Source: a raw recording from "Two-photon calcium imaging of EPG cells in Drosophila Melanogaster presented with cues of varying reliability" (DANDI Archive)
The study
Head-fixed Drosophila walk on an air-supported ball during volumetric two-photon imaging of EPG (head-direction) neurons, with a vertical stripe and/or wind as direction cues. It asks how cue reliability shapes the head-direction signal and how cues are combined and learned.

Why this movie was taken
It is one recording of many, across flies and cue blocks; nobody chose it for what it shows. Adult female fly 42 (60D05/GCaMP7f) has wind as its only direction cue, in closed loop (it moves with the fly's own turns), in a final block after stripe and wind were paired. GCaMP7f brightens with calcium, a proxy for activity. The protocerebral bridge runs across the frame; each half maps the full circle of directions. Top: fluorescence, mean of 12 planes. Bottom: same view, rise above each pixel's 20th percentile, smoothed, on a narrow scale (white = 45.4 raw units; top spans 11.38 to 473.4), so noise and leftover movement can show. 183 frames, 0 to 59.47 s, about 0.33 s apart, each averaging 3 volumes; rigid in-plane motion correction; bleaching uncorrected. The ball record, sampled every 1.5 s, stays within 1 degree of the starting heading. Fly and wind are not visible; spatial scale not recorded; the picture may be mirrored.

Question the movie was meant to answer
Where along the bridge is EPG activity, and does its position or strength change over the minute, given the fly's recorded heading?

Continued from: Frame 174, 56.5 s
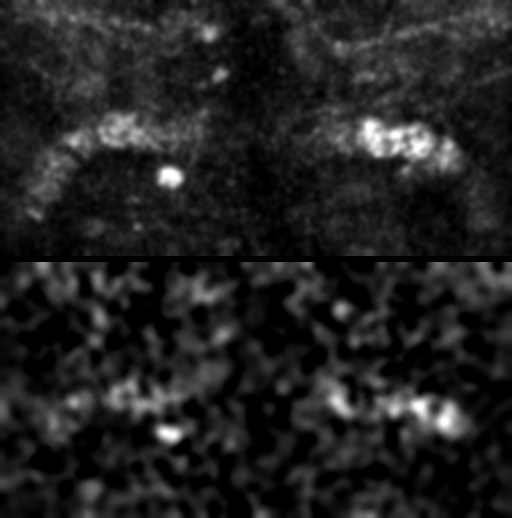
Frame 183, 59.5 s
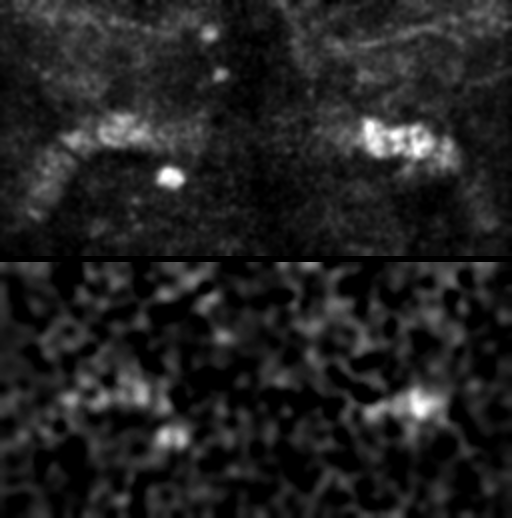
The EPG bump holds its tilt for about two seconds, sheds its outer flanks and then draws back toward its usual position. At 56.9 s the brighter copy surges in its lateral core, and from 57.5 to 57.8 s in the lateral glomerulus too, while the dimmer copy rises from its middle toward the midline, a matched lean of about five degrees. By 58.5 s the increment is smaller and confined to the lateral core. At 58.8 s a patch on the dimmer copy's lateral arm breaks the pairing, and at 59.1 s the whole brighter core rises again. By 59.5 s the rises lie on the brighter core, still strongest laterally, and the dimmer copy's middle glomeruli.

Shared inhibition probably trims the flanks as recurrent excitation holds the core. The spot below the bridge is raised throughout this stretch, rising and falling bridge activity notwithstanding, so it says little about these changes. This lean weakens the earlier idea of a fixed bias to the other side. Over the minute the core stays brightest in raw fluorescence: bump strength and shape fluctuate around one estimate, matching the steady heading, but wind's role remains untested.

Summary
EPG neurons form the fly's compass: one bump of activity around the ring appears twice in the bridge, once per half [PMC5440168]. In other work, recurrent excitation and broad inhibition sustain it, turning signals move it, and sensory cues anchor it. Here the middle glomeruli of both halves stay brightest in raw fluorescence from 0 to 59.5 s, while recorded heading stays within 1 degree. Around that core, activity swells and fades within about a second: broad surges at 10.1, 22.9 and 26.5 s and a strong central rise at 38.9 to 39.2 s, with dips near 5, 13.4, 17.3, 28.8, 37.5 and 55 s, all within about 9% of the core's mean. The bump also leans. Near 1, 20 to 23, 27.8, 29 to 31, 46.7, 49.7 to 50.6 and 54.2 to 54.6 s, the brighter copy gains medially and the dimmer one laterally. The pattern reverses near 5 to 6, 13.4, 14.7 to 16, 36, 39.5 to 41.5, 53 and 57.5 s. The leans last up to a few seconds; the largest, at 50.0 s, is about 17 degrees around the ring. Recurrent competition between neighbouring wedges probably produces this wobble. Landmarks around the bridge do not shift with it, so tissue movement is an unlikely cause.

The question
The movie largely answers it. EPG activity sits on the middle glomeruli of both halves throughout, with no lasting shift, as steady heading predicts; the position wavers by about 5 degrees (standard deviation) around one place. That bright patch is a sustained bump and not just uneven labelling: in this fly's stripe-only block the bump travels as the fly turns, and with it elsewhere the same glomeruli fall to about a third (brighter half) or two fifths (dimmer half) of their brightness here. Strength fluctuates without a decline; both cores end about 2 to 3% brighter than they began by linear trend, so bleaching does not dominate. Single flickers are small and individually doubtful, but across the minute the two copies swell together and lean together (correlations of about 0.6 to 0.7), whereas strips of tissue beside the bridge show no such coupling. One steady heading cannot show whether wind, ring dynamics or both hold the bump.

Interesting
First, the two copies lean together with no recorded turn. This could be internal noise in the ring, or turns missed by 1.5 s sampling. Confidence in the pairing is high, because neither in-plane displacement nor the brightness of fixed structures tracks it; confidence in the cause is low. Test it by comparing the decoded bump with full-rate ball data, and with wind on and off.

Second, opposite flanks of the brighter copy tend to trade off: when one gains, the other tends to lose. That favours small shifts of the bump over a general release of both flanks when central drive dips, although single moments such as 41.2 s do look flatter. Inhibition shared across the ring, whose source is still debated between Delta7 and ring neurons [PMC10353971], could enforce this competition. Silencing each in turn while measuring bump width and jitter would test it.

Third, the spot below the dimmer half flickers independently of bump strength over the minute and is equally bright in the stripe block while the bump travels. It is probably a soma or neurite outside the active compass set, or a fixed bright structure, and its few coincidences with bridge dimming (43.8 s) look like chance. Inspecting individual planes and tracing its connections would distinguish these.

